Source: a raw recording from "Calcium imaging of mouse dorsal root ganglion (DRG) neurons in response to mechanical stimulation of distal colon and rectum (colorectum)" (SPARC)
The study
Colorectum, spinal nerves and DRGs (T12 to S1) are kept connected ex vivo in 32–34°C Krebs solution. The authors stimulate the colorectum mechanically, then chemically, to characterise the chemosensitivity of its afferents and locate their cell bodies.

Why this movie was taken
One of many routine recordings, not chosen for its content. It shows the L6 ganglion of mouse 20200625 (female, 25.1 weeks, saline group). VGLUT2 sensory neurons express GCaMP6f, brighter when calcium rises; only a small share serve the colon. The stimulus, read from the file name, is probably graded colorectal distension (15 to 60 mmHg steps); onset times are not recorded. Top: widefield fluorescence, reduced in size. Bottom: same field, aligned, showing each spot's rise over baseline relative to its surroundings (black none, white 4%), lightly smoothed; it hides field-wide changes, and focus shifts, movement or debris can light it up. Rings or crescents when tissue shifts are probably dust. Contrast is fixed. 175 frames, one in 12 of 2100, so brief events can be missed; no time stamps (complete recordings last about 30 to 35 s). Scale unknown.

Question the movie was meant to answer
Does any neuron's calcium signal change during the recording, and if so where and when, as distinct from movement or focus change?

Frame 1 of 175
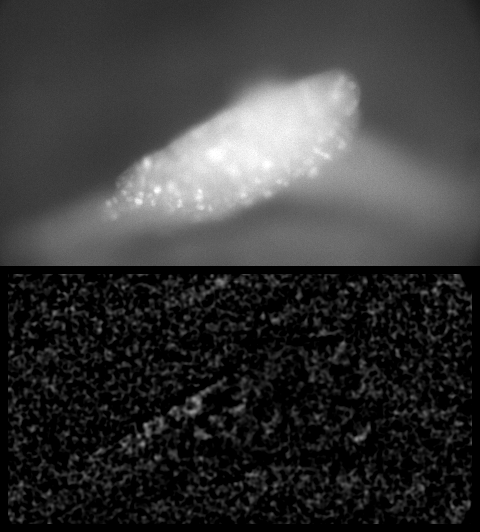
The L6 dorsal root ganglion is at rest here: no neuron stands out with a calcium rise. The ganglion is the swollen, bright body, and the dimmer bands leaving its two ends are probably the spinal nerve and dorsal root. Its VGLUT2 neurons carry GCaMP6f, and single round cell bodies are resolved mainly near the tapered end and along one flank, while deeper cells merge into a central haze. Some somata already outshine their neighbours, but one frame cannot separate higher resting calcium from more indicator or better focus.

Each sensory neuron sends one axon branch to the periphery and one to the spinal cord. Stretching the colorectum should open mechanically gated channels in its afferent endings, and the resulting spikes travel past the ganglion. Spikes that invade the soma open voltage-gated calcium channels, so GCaMP6f brightens within a fraction of a second and fades more slowly. The probable graded distension therefore asks which few cells serve the colon and at what pressure they respond.

The rise map shows mostly noise, plus a faint streak with a small ring along the ganglion's other edge. A line that follows a tissue border suggests slight displacement, and the ring probably dust, rather than firing neurons.

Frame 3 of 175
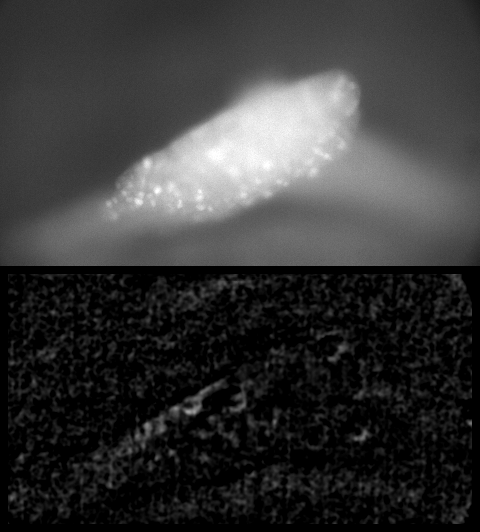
The ganglion's neurons stay quiet over this interval, probably about 0.4 s if the recording lasted the usual 30 to 35 s. A soma invaded by spikes should light up as a compact, filled spot within that time, but no resolved cell body at the tapered end or along the flank does so.

The rise along the opposite border persists and extends faintly toward the tapered end, while the ring on it becomes more of a crescent and similar arcs lie within the ganglion. Because GCaMP6f is normally kept out of the nucleus, an active neuron could look ring-shaped, but this ring is wider than the resolved somata and joins the edge streak. The ganglion has therefore more likely shifted slightly from its baseline position, beneath dust that stays fixed. Slow drift or gentle pull from the attached nerve could do this; the frames cannot tell whether distension has begun.

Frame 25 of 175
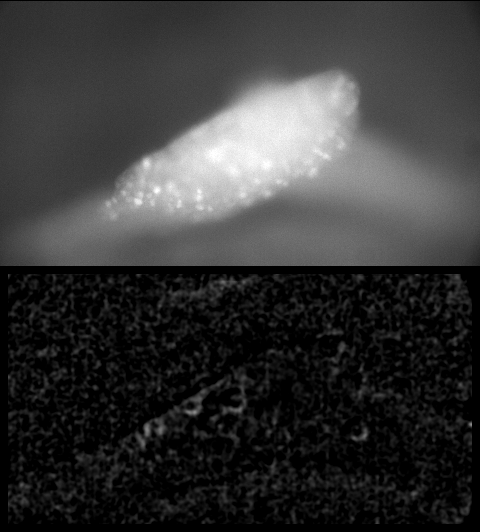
One neuron inside the blunt end gives the first calcium-like transient of the recording. About halfway through this stretch, roughly 4 s at the usual length, its fluorescence rises about 2% over its surroundings within half a second, then falls back over about 1 s. That is the shape spikes invading a soma should produce as GCaMP6f loads and then releases calcium. The ganglion hardly moves meanwhile, and the brighter soma beside it does not follow, so a shift or general refocus explains the rise poorly. On the rise map a fixed arc lies just beside the spot and partly masks it.

The bright soma on the border near the tapered end sits in a striped patch that has no onset and belongs to the border streak, so it is better read as a displaced bright cell. The arcs keep their places, as fixed dust would.

In the last steps the ganglion begins to shift slightly and the blunt-end cell starts to brighten again. Without the stimulus timing, the firing could be spontaneous or evoked.

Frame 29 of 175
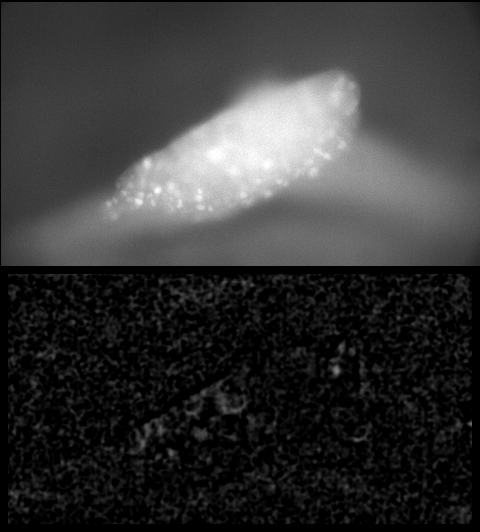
The neuron inside the blunt end brightens again, at the same place in the tissue as its first transient. It reaches nearly 3% over its surroundings by the end of this interval of less than a second, after falling back to its starting level a few steps earlier. A second rise and the filled, soma-sized shape favour spike-driven calcium entry. However, the ganglion also shifts by about a quarter of a soma width during the same steps, so this rise alone cannot separate firing from motion.

A broader spot in the central haze and a smaller one on or beside a soma toward the tapered end also strengthen, but more weakly. The border streak dims and a diffuse patch fills one of the fixed arcs, so a small tilt in focus could brighten these two together. Mild distension might recruit afferents and tug the nerve at once, but that is a guess. A calcium transient should go on to rise and decay independently of the tissue's position.

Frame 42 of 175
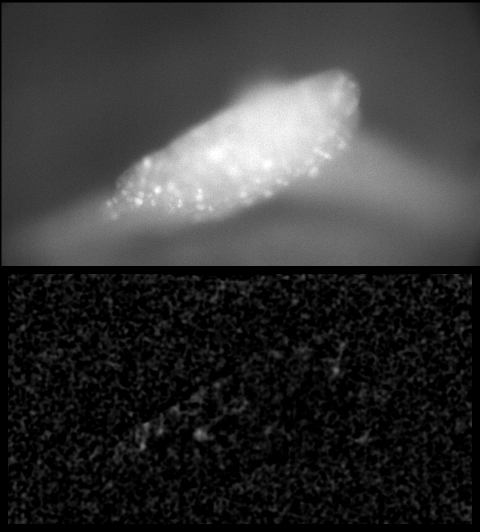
Two neurons now change brightness while the ganglion keeps still, which favours calcium over displacement. The blunt-end cell dims to about half its peak, then climbs back to nearly 3% over its surroundings within about 0.7 s. A renewed rise on an incomplete decay is what another burst of spikes should give. The second is a broader spot in the central haze, one deep neuron or a tight cluster. It nearly disappears, returns and strengthens by almost 1% within about a second, then holds.

The haze signal is the less certain of the two. Calcium in a soma below focus would be diluted by light from its neighbours, so a small rise does not mean weak firing, and a plateau would need continued spiking, as in a slowly adapting afferent. A slow change in focus could also hold it up.

The border streak and the patch over the fixed arc weaken although the tissue has not moved, so that patch is not simply a displacement signal. The small spot toward the tapered end vanishes quickly and was probably not a neuron responding.

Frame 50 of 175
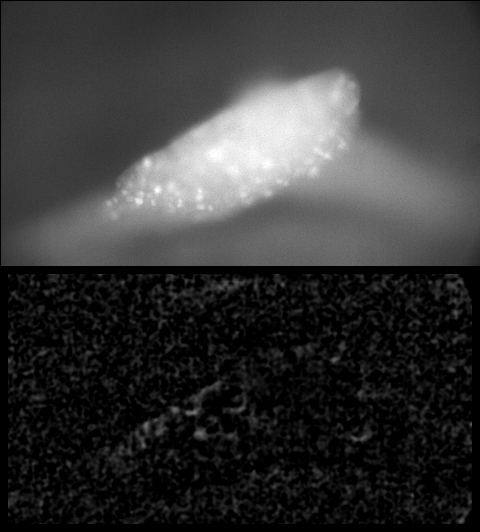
The blunt-end neuron stops signalling while the deeper candidate in the central haze keeps its raised level. The blunt-end cell holds near 2% over its surroundings for the first few steps, then drops to almost its starting level within about half a second. The ganglion is still at that moment and only later slips slightly toward its starting position, so the drop precedes the motion. GCaMP6f can fall this fast once spiking stops, so this fits the end of a burst.

The central-haze spot stays compact, filled and fixed in the tissue for about 1.5 s at the usual recording length, through that slip. The edge line and arcs soften and then return as sharp crescents, one of them over the attached nerve, where few somata are expected; these are fixed dust seen against moved tissue. The spot's independence from them modestly favours sustained calcium, as in a slowly adapting afferent, but a lasting focus change on a deep cell remains possible.

No other neuron joins in.

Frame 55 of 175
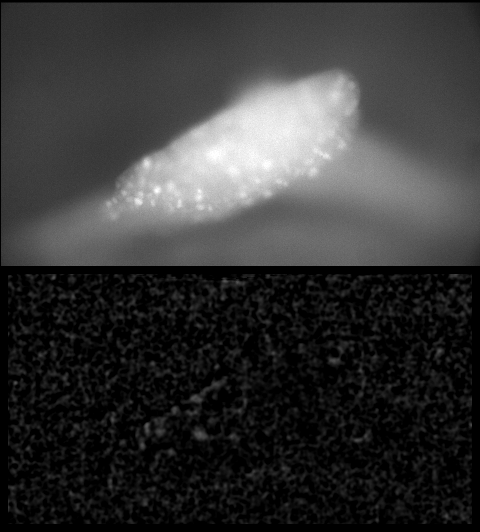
The blunt-end neuron probably gives another brief transient, the smallest so far. Its fluorescence steps up by nearly 2% at the start of this interval and falls back over about 0.8 s at the usual recording length, while the ganglion stays in one place. The sharp onset and slower decay suit a short burst of spikes, though the rise is only a few times the noise. The short streak on the rise map there is the cell's spot joined to the fixed arc beside it, not a cell being drawn out by motion.

The candidate in the central haze keeps a slightly lower but raised signal, with changes close to flicker that I would not read as pauses in firing. It appears to lie beside the brightest patch in the haze rather than on it, so refocus of that patch could still contribute.

The border streak and internal arcs fade near the end as the ganglion begins to move again, farther from where it started.

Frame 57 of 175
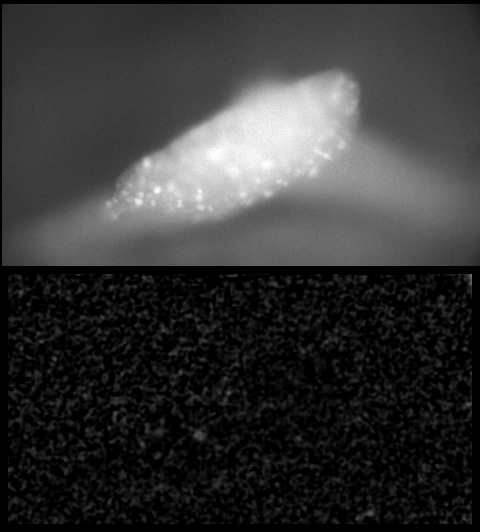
The ganglion jumps abruptly, by about a third of a soma width in one 0.2 s step and farther from where it started, and the candidate neuron in the central haze keeps its raised signal through it. The border streak, the internal arcs and the crescent over the attached nerve fade on the rise map because the tissue now lies near its average position for the recording, not because it has returned to its starting place.

The haze spot stays compact, filled and fixed in the tissue, so sideways displacement explains it poorly. Sustained calcium entry in a deep afferent remains possible, as does a lasting focus change. The blunt-end neuron stays near its resting level after its brief transient, which had already faded before the jump.

A faint new spot appears well outside the ganglion, where no cell bodies are expected, so it is probably dust or debris. No other neuron clearly joins. What drove the jump is not recorded.

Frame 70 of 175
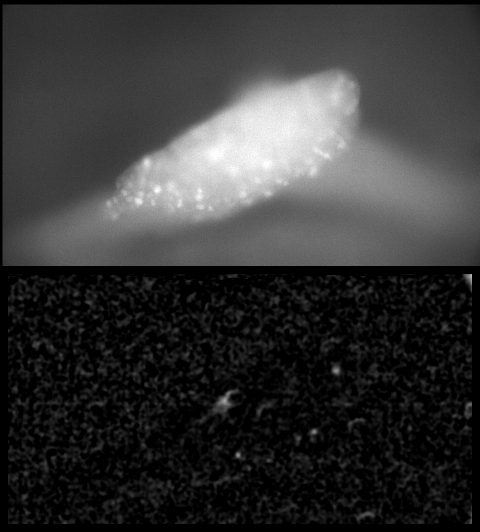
Several neurons change brightness over this interval, about 2.5 s at the usual length, while the ganglion holds the position it has just jumped to. Two compact spots appear on or beside flank somata, one midway along and one closer to the blunt end, and strengthen over about a second. A neighbour of the second joins later, then the blunt-end neuron climbs from its resting level to nearly 3% over its surroundings. The midway spot persists, while the second begins to dim as its neighbour brightens. Separate onsets in still tissue suit cells firing independently, as afferents with different thresholds would.

The flank spots first appear with the jump, however, so small bright somata settling or refocusing could explain them. The blunt-end rise starts more than a second later and is harder to attribute to motion. The patch that fills beside the central arc drifts by more than a soma width, so it is unlikely to be one fixed cell.

The haze candidate fades over about 1.2 s without any shift, as it would if spiking stopped, though slow refocusing could do the same.

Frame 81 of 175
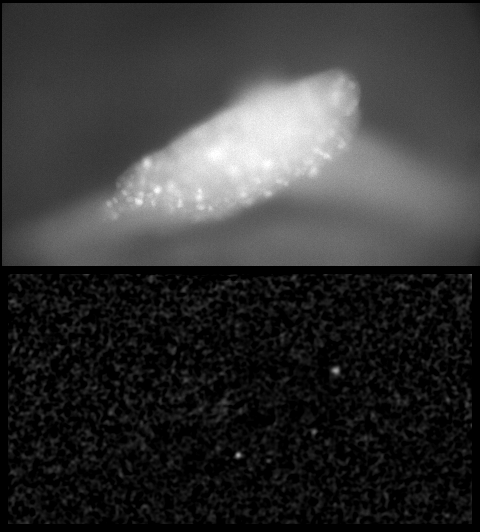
The blunt-end neuron reaches its highest calcium signal so far and then sustains it. Its fluorescence climbs to about 4% over its surroundings within the first 0.7 s (at the usual recording length), then settles near 3%. The ganglion hardly moves during the climb, the brighter soma beside it does not follow, and the spot is the size of a soma and stays at the same place in the tissue. Spike-driven calcium entry is therefore the best explanation. Holding for a second or more exceeds a single brief GCaMP6f transient, so firing probably continues, as in a slowly adapting stretch afferent; a link to distension remains a guess.

The midway flank spot also holds, with no clear trend, and stays a weaker candidate. The older of the two flank spots nearer the blunt end is lost early, before the ganglion moves, while its neighbour dims as the tissue slips partly back in the last few steps and so may owe its signal to position. The patch beside the central arc drifts onward and fades, unlike a fixed cell. The central-haze candidate does not return.

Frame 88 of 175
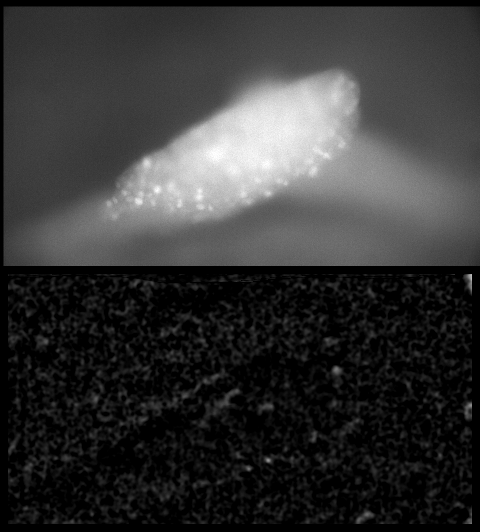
The ganglion jerks abruptly at the end of this interval, by about two-thirds of a soma width within one 0.2 s step, while the blunt-end neuron's calcium signal is slowly declining. The jerk runs sideways to the ganglion's long axis, toward its smooth border, and shifts the whole ganglion without visible stretch. A straight tug along the nerve is therefore not the obvious cause; the bath, chamber or stage could also have moved. Two small spots that sharpen on the flank at that moment are better explained by displaced somata than by new firing.

Before the jerk the tissue is almost still. The midway flank spot fades over about 0.6 s, a plausible rate for GCaMP6f after spiking slows. A fuzzy spot on or beside somata near the tapered end appears, peaks and fades within about 1 s. It looks transient-like, but it is weak and happens only once here, so a focus change or debris cannot be excluded.

The blunt-end neuron dims from about 3% to 2% over its surroundings but stays fixed in the tissue through the jerk, as a firing cell should and fixed dust should not.

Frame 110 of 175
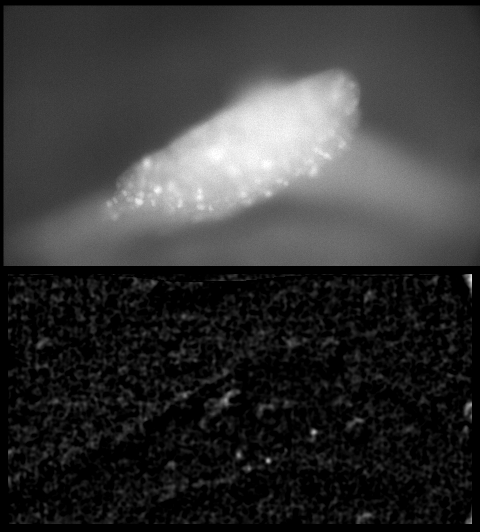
The blunt-end neuron gives two more calcium rises and then falls silent, all while the ganglion stays displaced. Its fluorescence climbs to nearly 4% over its surroundings within half a second of the jerk and decays over about a second. It then rises again to about 3% and returns to its resting level about a second after that. Rise, partial decay and renewed rise in tissue held in one place are what separate bursts of spikes should produce, and the spot keeps the same place and soma size each time. A slow refocus would hardly reverse twice while neighbouring somata stay unchanged. The final decline suggests firing that tapers off, as in an adapting afferent, though the stimulus timing is unknown.

On the flank, a spot by the bright somata nearer the blunt end appears early and holds, while two nearer the middle strengthen later. Their different timing permits separate firing, but small bright somata held off their average positions explain these lasting points more simply. What holds the ganglion in this position is unknown.

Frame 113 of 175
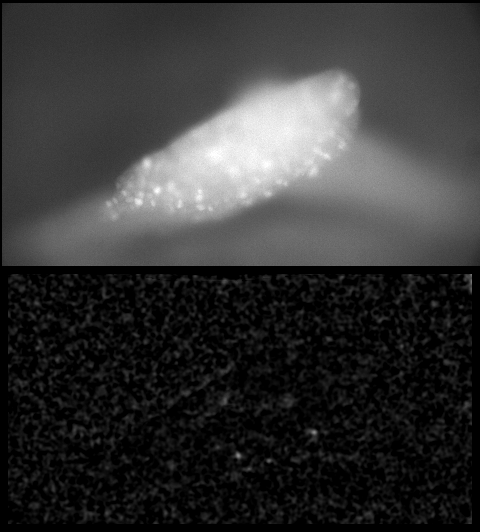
The ganglion slips about half of the way back toward its starting position, and two flank neurons keep their raised signals through the move. For about 0.4 s, at the usual recording length, little changes; then the shift happens within a single 0.2 s step, and the dark band beside the border and the arcs largely vanish. The whole ganglion moves together without visible stretch, so a release of tension on it and a movement of its bath or support are both possible.

The spot nearer the blunt end weakens but remains, and the one toward the middle of the flank stays compact and strengthens slightly, while the other middle spot fades as the ganglion returns and so is probably a displaced soma. My last note's explanation, that displacement accounts for all three, is now weaker for the two survivors, especially the middle one. Calcium held up by recent or continued spiking could outlast the move, since GCaMP6f can take longer than one step to fade. Residual refocus remains possible. The blunt-end neuron stays at its resting level, silent before and through the slip.

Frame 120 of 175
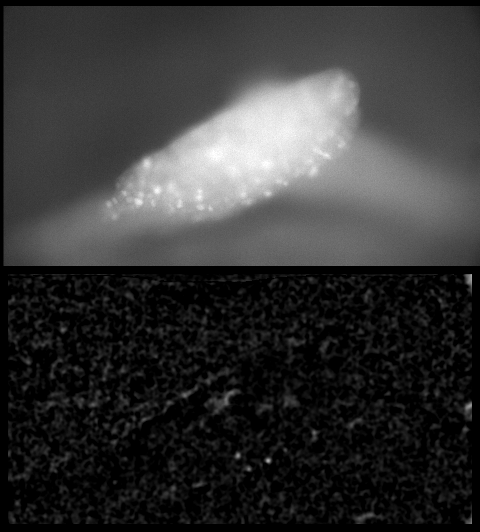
Two flank neurons that kept their signals through the last slip now part ways. The spot nearer the blunt end fades over about 0.7 s (at the usual recording length) while the ganglion is still. A decline at that pace suits GCaMP6f after spiking stops, but the spot was strongest while the ganglion was displaced, so slow mechanical settling fits too. The spot toward the middle of the flank holds at about 3% above its level early in the recording, when the ganglion lay nearby, and dims only in the last step. It remains the better flank candidate for sustained calcium, though a focus difference cannot be excluded.

A diffuse glow in the haze, toward the blunt half, rises and weakens within about a second. It keeps its place in the tissue, so a neuron below focus could cause it, but it is too broad and weak to assign to one cell.

The ganglion then jerks again by nearly half a soma width, after a patch has built over the central arc, and the border line and dark band return abruptly. The neighbouring middle spot, lost during the last return, comes back with this jump, which strengthens its reading as a displaced soma. The cause of these repeated jerks is not recorded.

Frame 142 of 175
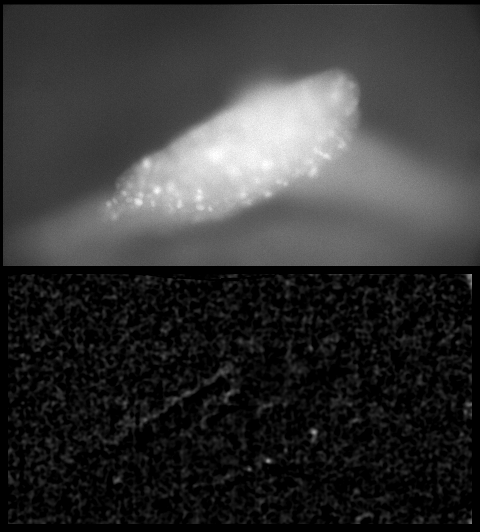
The blunt-end neuron gives one small, brief calcium rise while the ganglion stays displaced after its jerk. Midway through this stretch, about 4 s at the usual recording length, its fluorescence steps up by about 2% within 0.4 s and fades over about the next second. The tissue is still when this happens, and the spot sits where the cell's earlier transients did, so a short burst of spikes is the best reading, though it is weaker than before.

The border line and dark band persist throughout as the ganglion eases back only slightly, while the patch over the central arc thins to a faint outline. The flank spot nearer the blunt end rebuilds within about 1.5 s of the jerk and holds. Because it faded when the ganglion last returned, I now doubt my suggestion that its fading was GCaMP6f decay; a bright soma off its average position explains both changes more simply. A middle flank spot that falls on a resolved soma also lasts through the displacement.

The middle spot that survived the earlier slip fades within about 2 s despite the sustained shift. Spiking that stopped could do this, but so could slow refocusing.

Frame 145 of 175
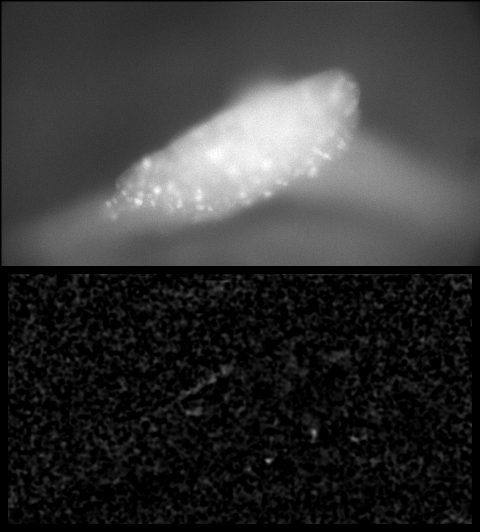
The ganglion slips most of the way back toward its starting position, and no neuron starts a clear calcium rise. It keeps still until the last step of about 0.2 s and then moves by about half a soma width at once; the border line and arcs that seem to fade or linger are partly carried over by smoothing of the rise map. A sudden release of tension would fit such a slip, but the whole ganglion moves together, so a shift of its bath or support would look the same.

The two main flank spots, one nearer the blunt end and one on a middle soma, outlast the slip but look weaker, while their small neighbour nearly vanishes. This survival does not prove firing, because one step is too short for GCaMP6f or the smoothed map to fade fully. The blunt-end neuron stays at its resting level through the move, so changing position by itself does not light it up. A new faint mark lies over the attached nerve, where few somata are expected, so it is more likely dust than a neuron.

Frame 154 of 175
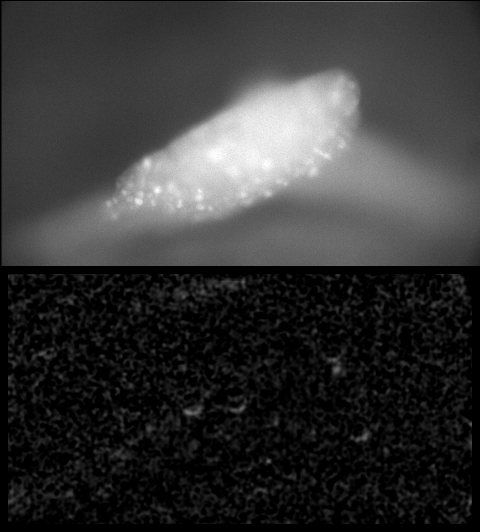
The blunt-end neuron fires again, on the evidence of a calcium rise that develops while the ganglion is still. The rise begins about 0.3 s after the slip has ended (at the usual recording length), climbs to nearly 3% over its surroundings within about 0.7 s, then dips and holds near 2%. Its spot has the same place and soma size as in every earlier transient. A displaced soma should change with the slip itself rather than keep brightening afterwards, so renewed spiking in the same cell is the better explanation. The small arc just above it is fixed dust. Whether the slip helped excite the axon, or the two merely fell close together, is unknown.

The border line vanishes within about 0.4 s as the smoothed map catches up with the new position, while crescents sharpen inside the ganglion and over the attached nerve. Their matching orientation supports fixed dust, including the nerve mark noted before. The flank spot nearer the blunt end fades within about 0.7 s and the middle one nearly disappears, strengthening the view that both were mainly somata off their average positions.

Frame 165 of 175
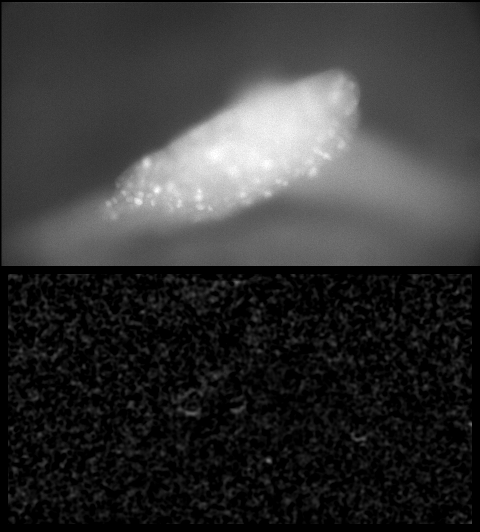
The blunt-end neuron sustains its calcium signal, peaks once more and then returns to rest. It holds near 2% over its surroundings for about 1 s (at the usual recording length), reaches about 2.6%, and fades over roughly the next 0.8 s. This decay suits GCaMP6f after spiking stops. The ganglion shifts only slightly in this time, by well under a quarter of a soma width, back and forth, and the cell's signal does not step with it. A slip out of position therefore explains the fading poorly, although a faint border line returns as it ends.

The middle flank soma does the reverse: its small spot, nearly gone before, sharpens as the border line reappears. This repeats its earlier link with displacement and argues against independent calcium entry there. The crescents inside the ganglion and over the nerve persist, as fixed dust would. No other neuron clearly joins.

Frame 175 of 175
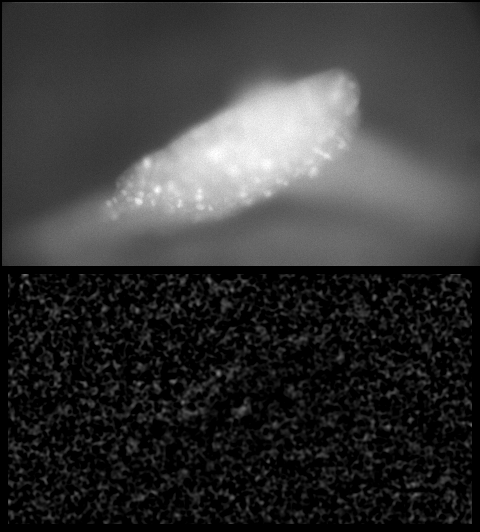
The ganglion ends with its active neuron at rest. Over this interval, about 1.7 s at the usual recording length, the blunt-end cell stays at its resting level, and no other neuron starts a calcium transient. The tissue makes only small shifts. Crescents persist inside the ganglion and over the attached nerve, as fixed dust would, and blur in the last step, where grain also rises, so faint new dots are not evidence of firing. A short arc inside the blunt end is dust beside the cell rather than the filled cell.

The middle flank soma loses its small spot over roughly 1 s. GCaMP6f could decay at this pace, but the spot's repeated appearance with displacement makes a settling soma likelier.

Across the recording, the blunt-end neuron alone shows repeated rises and decays that are independent of motion, so it very probably fired. The central-haze spot and one middle flank spot remain weaker candidates. Colon afferents elsewhere may have been below threshold or too deep to resolve, and without stimulus timing neither the firing nor the silence can be tied to stretch.

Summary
VGLUT2 sensory neurons in this L6 ganglion carry GCaMP6f. From other work, stretch of the colorectum opens mechanically gated channels in afferent endings, and spikes that reach the soma admit calcium and brighten the indicator; in a like preparation GCaMP6f transients followed single evoked spikes up to about 4 Hz (PMC6513768). Times assume the usual 30 to 35 s length.

One neuron inside the blunt end very probably fired. Its fluorescence rose by about 2 to 4% over its surroundings and decayed again several times: near frames 13, 28 and 37 (about 2 to 7 s), weakly at 51, strongly from 65 to 104 with peaks at 74, 91 and 100 (about 12 to 20 s), briefly at 133, and from 147 to 164 (about 27 to 32 s). Other sites changed less: a central-haze spot to about frame 62, and small flank spots from frame 57.

The ganglion also moved as a unit, by up to about one soma width: outward near frames 25 to 28, 56, 88 and 120, and back near 49, 81, 113 and 145. Some flank spots came and went with these shifts. The movie shows neither the colon nor the stimulus.

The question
Yes, most likely in one neuron. The blunt-end cell rose and fell while the ganglion was still (frames 13, 31 to 45, 64 to 74, 91 to 105, 133, 147 to 151), stayed at the same place in the tissue through every jerk, had the size of a soma, and was not followed by the bright soma beside it. Displacement, fixed dust and general refocus all fit this poorly. The rises are small and often build over several steps, so single spikes cannot be counted; the earlier study required 3% within 200 ms (PMC6513768).

The haze spot is a weaker candidate: it also changed by almost 1% in still tissue, but slowly. One middle flank spot held about 3% above its early level at similar tissue positions, so displacement alone does not explain it, though focus might. The other lasting flank spots behave mostly as displaced somata. Brief, deep or field-wide responses could have been missed. Because stimulus onsets are unknown, the firing may be evoked or spontaneous, and silence elsewhere does not show insensitivity to stretch.

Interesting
1. The blunt-end neuron fires in episodes, one lasting about 7 s, separated by silence. It could be an afferent answering distension steps, which lasted 5 s each in earlier work (PMC6513768), or an irregularly active cell, since it signals within the first 3 s. Firing is likely; its cause is unknown. Record pressure with the images, repeat the steps, and test whether blocking spikes with tetrodotoxin (resistant sodium channels may need another blocker) or cutting the nerve abolishes it.

2. The ganglion jerks sideways to its long axis, holds and slips back, each within about 0.2 s and without visible stretch. Nerve traction, bath flow or a stage movement could do this, and any pull might itself excite axons. Motion is certain; its cause is a guess. Colon contraction is less likely if the Krebs contained nifedipine, as in the earlier preparation (PMC6513768). Film the colon and a fixed mark in the chamber, or anchor the nerve.

3. The small flank spot midway along brightens near frame 57 and is lost by about 131, with a dip between. It could be a slowly adapting neuron or a small soma passing through focus. Confidence is low. A calcium-independent red marker and optical sectioning would separate the two.

